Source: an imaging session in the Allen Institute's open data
# A motionless picture sets visual cortex pulsing

Nothing on the screen moved for seconds at a time, and for most of the hour the mouse did not move either. Yet its primary visual cortex kept shifting between two modes. In one, neurons tuned to the stripes on the screen held a steady signal. In the other, cells at every depth pulsed together 3.7 times a second while the deepest of them lost activity. These bouts filled about two fifths of the time that stripes were shown, and almost none of the time that the screen was grey.

The rhythm looks like a cortex that has stopped watching, but it did not stop the mouse from seeing. The stripes stayed legible throughout, and while the mouse was working, a change arriving mid-bout was reported as quickly as any other. A small, scattered group of cells, most common near the surface, even became more active.

## The circuit and the task

Primary visual cortex receives the retinal image through the thalamus and sends feedback to it. Its cells are selective for the orientation of edges, and many also for phase, meaning where the light and dark bars fall.

This session, from the Allen Institute, followed 3,870 neurons in one head-fixed, seven-month-old male mouse. They lay in a column 400 µm wide, at eight depths from 46 to 319 µm, each sampled 9.5 times a second. The calcium indicator, jGCaMP8s, was targeted to cell bodies of excitatory and inhibitory neurons alike, so cell types are unknown. Activity is given in units of each cell's own standard deviation (SD).

The mouse was at an early stage of learning to detect change. A stationary grating stayed on the screen for a median of 8.4 s, then switched directly from vertical to horizontal or back. Each orientation came in two versions, rotated by 180°, which I treat as two phases. A lick within a second of the change earned water and counted as a hit. A drop came free on the first five changes and after every ten misses in a row. Five minutes of grey screen preceded and followed the hour of gratings, and a short repeated film ended the session.

The mouse knew the rule but seldom used it. In two spells of under five minutes each it hit 54 of 58 changes, where chance licking would have given about 5%. In the rest of the hour it hit 11 of 269. It shuffled on its wheel but almost never ran. The cells were healthily visual: 85% distinguished among the gratings and 80% responded repeatably to the film.

## A rhythm that depends on the picture

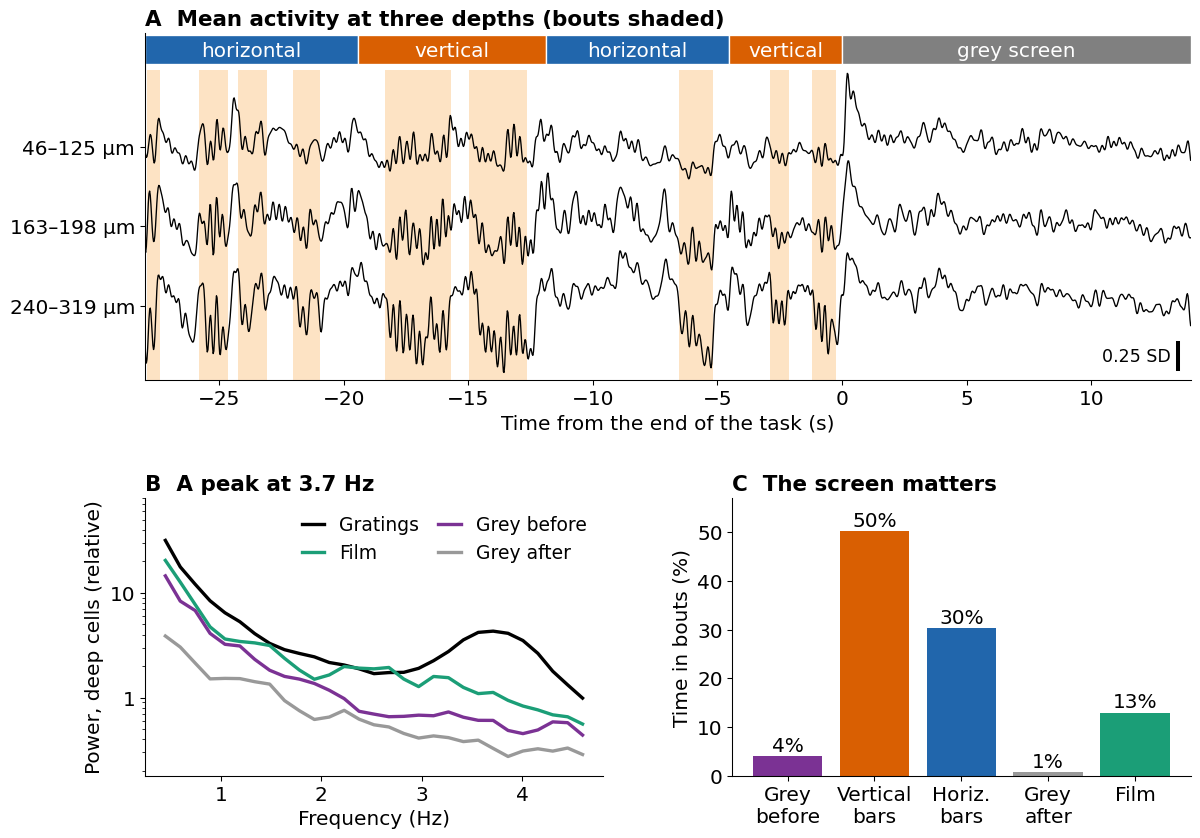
**1. The whole column pulses in bouts.** A bout here is at least 0.7 s of strong oscillation near 3–4.5 Hz in the summed activity of the deeper cells (panels A and B). There were 814 in the hour, with a median length of 1.5 s, or five to six cycles. They occupied 41% of the task. The rhythm's strength is graded, so stricter and looser criteria give 31% and 52%.

Among cells not used to detect the bouts, 93% followed the beat. Some of that is shared background light, but 59% still did so with the surrounding glow fully subtracted. The depths pulsed within about 20 ms of one another. Cells at 198 µm came first and those at 46 µm last, although such small lags could partly reflect differences in calcium kinetics.

Breathing can shake the brain at a similar rate, but shaking should brighten some cells and dim others. Here more than 99% of the entrained cells rose and fell together, and tuned cells pulsed about 1.5 times as strongly when their preferred orientation was on the screen. Nor is this a faster rhythm disguised by slow sampling. The depths were scanned in successive pairs, and the wave advanced between scans by roughly the amount expected for 3.7 Hz.

Other work describes a 3–5 Hz, alpha-like rhythm in awake mouse visual cortex. It can be visually evoked and lowers the responsiveness of neurons (Einstein and colleagues, 2017), and it is tied to activity in the visual thalamus (Nestvogel and McCormick, 2022). This is very probably the same rhythm, generated in the loop between thalamus and cortex. On grey it came about 0.5–2.5 times a minute, in line with the 1.5 reported for a blank screen with a different method (White and colleagues, 2026). Under gratings it came about 14 times a minute.

**2. Stillness is not enough; the screen matters.** Bouts filled 4% of the grey period before the task and under 1% of the one after it (panel C). They took up 43% of the last minute of gratings and 2% of the next two minutes of grey. The film gave 13%, without a distinct spectral peak. Counting only moments when the mouse was still, the contrast remained: 49% for gratings, against 4% and 1% for grey. The deep cells were not simply too quiet on grey to reveal a rhythm, since their mean signal after the task was about four fifths of its level during it.

Even orientation mattered. Bouts filled 50% of the time under vertical bars and 30% under horizontal bars. In 95 of 111 consecutive pairs of ignored gratings, the vertical one had more. Untuned cells showed the same bias, and the mouse hit changes to the two orientations equally often (21% and 19%).

My guess is that steady patterned input pushes the thalamocortical loop of a resting animal into a range where it oscillates. Familiarity may help, since familiar gratings are known to evoke oscillations near 5 Hz (Gao and colleagues, 2021). One session cannot test that, and I have no explanation for the vertical bias. Grey also meant no task, and pupil size was unavailable, so arousal may contribute to the quiet of both grey periods.

## Who falls and who rises

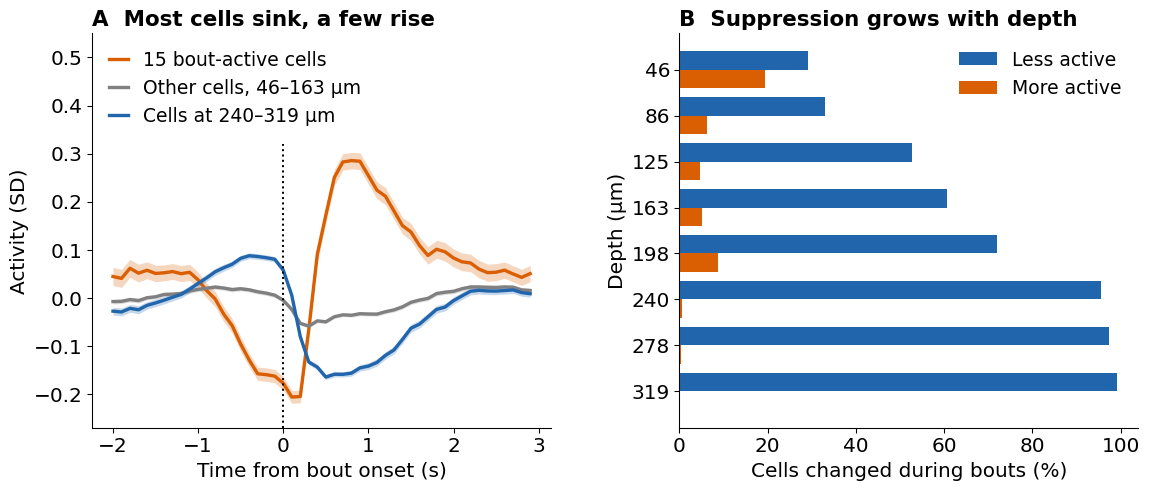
**3. Bouts suppress the deep cells and turn down the picture without erasing it.** During bouts, 97% of cells at 240–319 µm were reliably less active, compared with 32% at 46–86 µm (panel B). With background fully subtracted, the figures were still above 80% and about 20%. Deep activity fell within a few tenths of a second of bout onset (panel A). Averaged over a bout, the drop was 0.29 SD at the deepest level and 0.03 SD at the shallowest. Weaker signals near the surface exaggerate this contrast, but among the clearest cells the deep ones still fell more than twice as far.

The visual signal shrank more evenly. In tuned cells, the difference between the preferred grating and the orthogonal ones fell to 63% of its size outside bouts, ranging from 56% to 73% across depths. The result was similar, 66%, when the mouse was still throughout. Even so, half a second of population activity identified the orientation essentially without error, inside bouts or out. Probably each cycle contains a silent interval followed by a brief window in which the visually driven cells fire again.

Bouts also account for much of the variability that deep cells share. With the average grating responses removed, deep pairs had a mean correlation of 0.10. Outside bouts it was 0.05, the same as on the first grey screen. Shallow pairs stayed near 0.04 either way. Activity on grey bore only a faint imprint of grating preference. Cells preferring the same grating correlated at 0.040 before the task, against 0.034 for cells preferring orthogonal ones; during the task the figures were 0.081 and 0.060.

**4. A scattered group of cells does the opposite.** About 5% of cells were reliably more active in bouts, including 19% of the sparse cells at 46 µm, presumably layer 1. The fifteen strongest gained more than 0.25 SD. Six lay in that top plane, which held under 4% of all the neurons, and none lay below 198 µm. The property was stable: all 23 cells that met this criterion in the first half-hour rose again in the second.

The fifteen dipped in the second before a bout, while deep activity was high, then climbed to a peak about 0.8 s after its onset (panel A). They did not fill the gaps between beats, but pulsed in step with everyone else. All fifteen were below their average activity when the mouse moved the wheel, whereas other cells were on average above theirs.

They behaved as a group, despite lying a median of 180 µm apart. Their mutual correlation was 0.35, against 0.08 for other strongly rhythmic cells at the same depths. They stayed linked on the grey screens, where bouts were rare: 0.24 against 0.06 before the task, and 0.13 against 0.03 after it.

Particular inhibitory types are known to be most active in resting, oscillatory states, including parvalbumin basket cells and one subtype of neurogliaform cell (Bugeon and colleagues, 2022). Since layer 1 neurons are inhibitory, at least the shallowest members are probably interneurons sharing a common input. Their rise comes after the deep cells begin to fall, which argues against their starting the suppression.

## The rhythm and the animal's choices

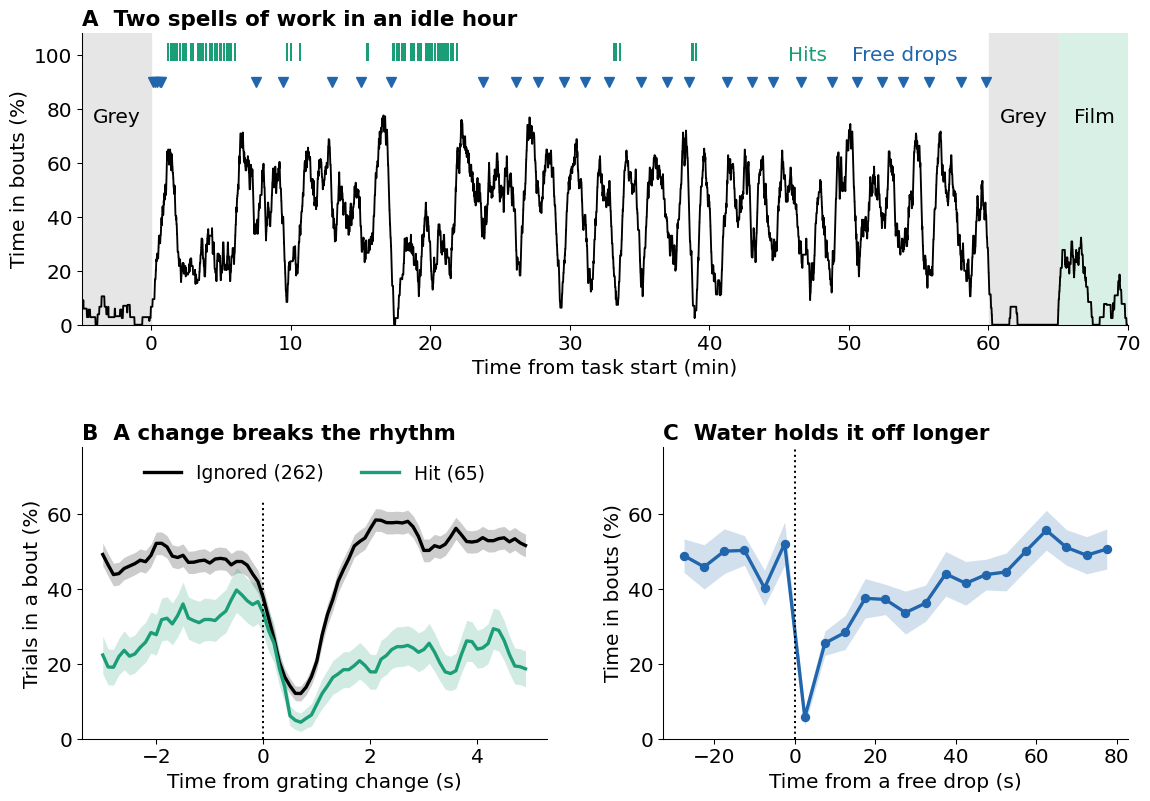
**5. A change breaks the rhythm, and the rhythm does not explain the misses.** Bouts were less common while the mouse worked (panel A). They filled 27% of the time under gratings it had responded to and 47% under those it ignored. Much of that gap went with movement. Bouts filled only 7% of the time when the wheel was moving, and in still moments the two figures narrowed to 40% and 51%.

A new grating interrupted the rhythm even when the mouse ignored it (panel B). Of 113 ignored changes that arrived during a bout, only about a fifth found the cortex still oscillating 0.6 s later, compared with 58% at equivalent moments without a change. The interruption also occurred on trials with no wheel movement. It was brief: two seconds after an ignored change, the rhythm was back on 56% of trials, slightly more than before.

This reset may be why bouts cost the mouse so little. During its two working spells it hit 19 of 21 changes that arrived in a bout and 35 of 37 others. Its median reaction time was 0.66 s in both cases. These are small numbers, from spells picked for their success, and a subtler task might reveal a cost. Over the whole hour it hit about 16% of changes in bouts and 22% of the others, but more than half of its misses came outside bouts.

Cortex also registered the changes that the mouse ignored. The first 0.35 s of the response identified the new orientation on virtually all 262 misses. That early response pattern was less than 10% weaker than on hits, a difference within chance. The failure to lick probably arose beyond this circuit, in motivation or action.

Water had a longer reach than a visual change (panel C). Around the 25 free drops that followed misses, bout time fell from 48% beforehand to 4% at 1–5 s. It was 26% at 5–15 s and recovered in about a minute. Arousal and the movements of drinking are the likely causes. Water sometimes restarted work: all five returns to the task, including the second spell, began within three changes of a free drop. The other 20 drops brought no hits, so quieting the rhythm was usually not enough.

## What the cells make of a picture that stays

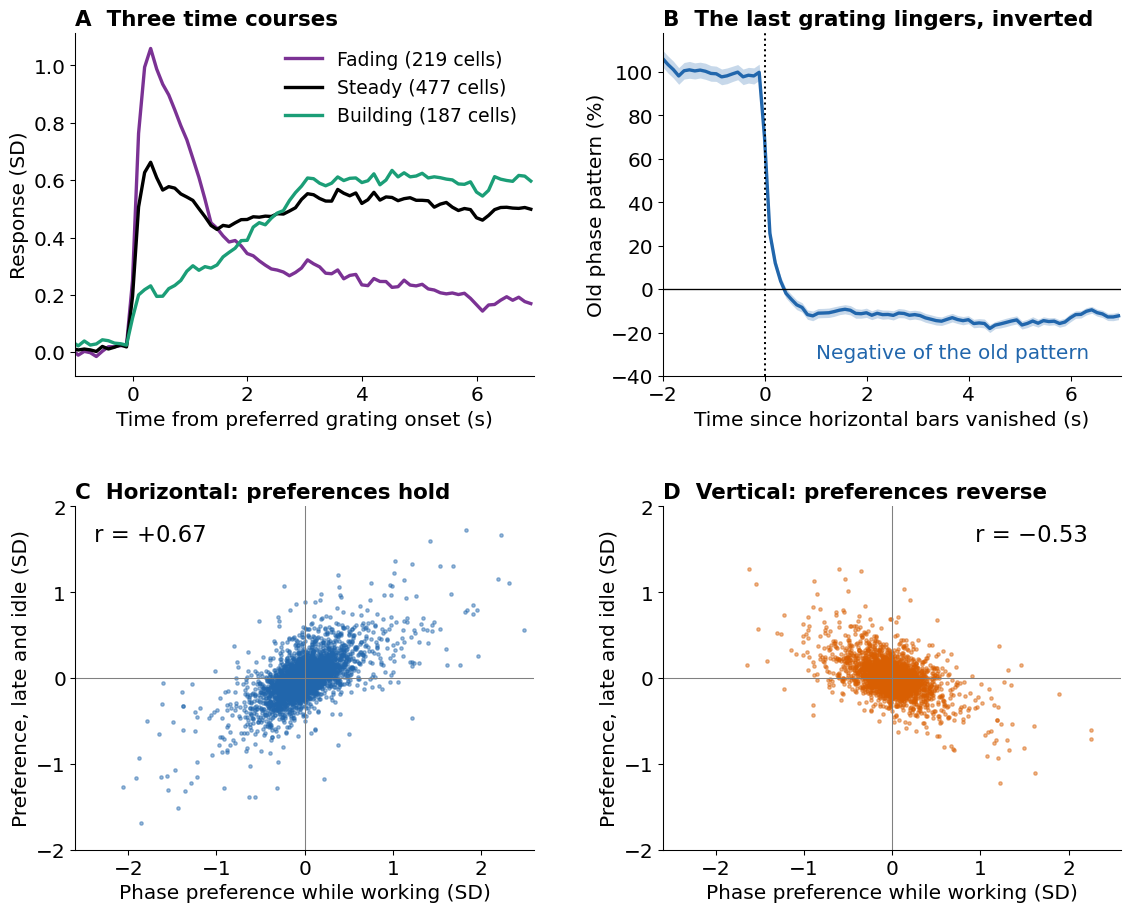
**6. The signal holds while the cells carrying it change.** A motionless image might be expected to fade from cortex. Tuned cells did give an onset burst, about 0.7 SD at 0.3 s, that settled to about 0.5 SD. But their preference for their grating held: it measured 0.41 SD just before the one-second mark, 0.47 SD at 3–4 s and 0.49 SD at 10–15 s in the gratings that lasted that long.

That steady total hides a handover (panel A). I divided 883 strongly tuned cells according to whether their early and late responses differed twofold, and measured them on separate trials. A quarter faded, from 0.89 SD in the first second to 0.21 SD at 4–7 s. Just over half held steady. A fifth built up, from 0.23 to 0.60 SD, taking about three seconds to reach a plateau. All three occurred at every depth. They are divisions of a continuum, and counting cells with only a brief response raises the fading share to nearly half. A cell's early response predicted its late response poorly (correlation below 0.3), although each was highly repeatable (0.94).

The build-up persisted outside bouts, so it is not just recovery from the rhythm, and it occurred on hits and misses alike. Slow accumulation of calcium could contribute, though neighbouring cells with the same indicator peaked in about 0.3 s. One plausible mechanism is that the early responders recruit inhibition, which relaxes as they adapt and lets other cells through.

**7. The previous grating lingers, partly as a negative.** When horizontal bars gave way to vertical ones, the population pattern that marked their phase disappeared in about 0.4 s and then reversed (panel B). Cells that favoured the vanished phase were now, on average, less active than they were after the other phase. This inverted pattern was 10–15% of the original in size, and it had not decayed after seven seconds.

The past could be read on single trials. Activity under the new grating identified the phase of the previous horizontal one on 97% of trials at 1–2 s and 81% at 5–7 s, with chance at 50%. The negative was only a small part of this trace. Alone it gave about 70% at 1–2 s, and the trace correlated with the old pattern at only −0.2 to −0.3. Previous vertical gratings left a partly inverted trace too, read correctly on 73% and 65% of trials. The phase of the upcoming grating could not be predicted, which argues against slow drift. Lingering calcium may aid the early reading, but cannot produce a negative.

A negative afterimage is one likely source. Adaptation in the retina or thalamus would superimpose a faint reversed copy of the old bars on the new ones, and the mixture might drive cells that neither grating drives alone. Fatigue of the cortical cells themselves could give the same sign, and the recording cannot separate the two.

**8. Preferences between the vertical gratings reverse late in the session.** Cells that favoured one horizontal phase during the working spells still favoured it on ignored trials in the last half-hour (panel C). For vertical gratings, they tended to swap (panel D). Across cells, early and late preferences correlated at +0.67 for horizontal bars and −0.53 for vertical bars. Of 256 cells with a marked vertical phase preference, 84% changed sides, against 8% of 360 for horizontal. A readout based on the working spells ranked late pairs of opposite-phase trials correctly 99% of the time for horizontal bars and only 13% for vertical bars, far below chance.

The code for orientation itself was preserved (correlation 0.75), so the cells had not drifted out of view. Idleness alone did not cause the reversal, because ignored trials between the two working spells kept the original vertical preferences (+0.53). Time alone did not either, because the 13 later rewarded vertical trials leaned back towards them (+0.32).

The simplest explanation lies in the eye. Head-fixed mice move their eyes mainly horizontally, together with attempted head movements (Meyer and colleagues, 2020). A sideways shift of one bar width would exchange light and dark for vertical stripes and leave horizontal stripes unchanged. Consistent with this, successive showings of the same vertical grating evoked similar patterns when the mouse stayed still between them (correlation 0.27) but not on the dozen occasions when it moved (0.06). Horizontal patterns suffered less (0.27 and 0.17). No eye position was available, so this remains an inference. If it is right, the cells never changed their tuning, and the resting gaze of the idle mouse settled somewhere new.

## What this adds up to

In this one mouse, a constant picture did not produce a constant cortical state. The activity of a cell depended on how long the grating had been there, which grating came before, probably where the eye was resting, and whether the column was in a bout. Orientation, the one feature the task required, remained readable through all of these. The thalamic origin of the rhythm, the identity of the cells that rise with it and the shift of gaze are the main points still to be measured directly.

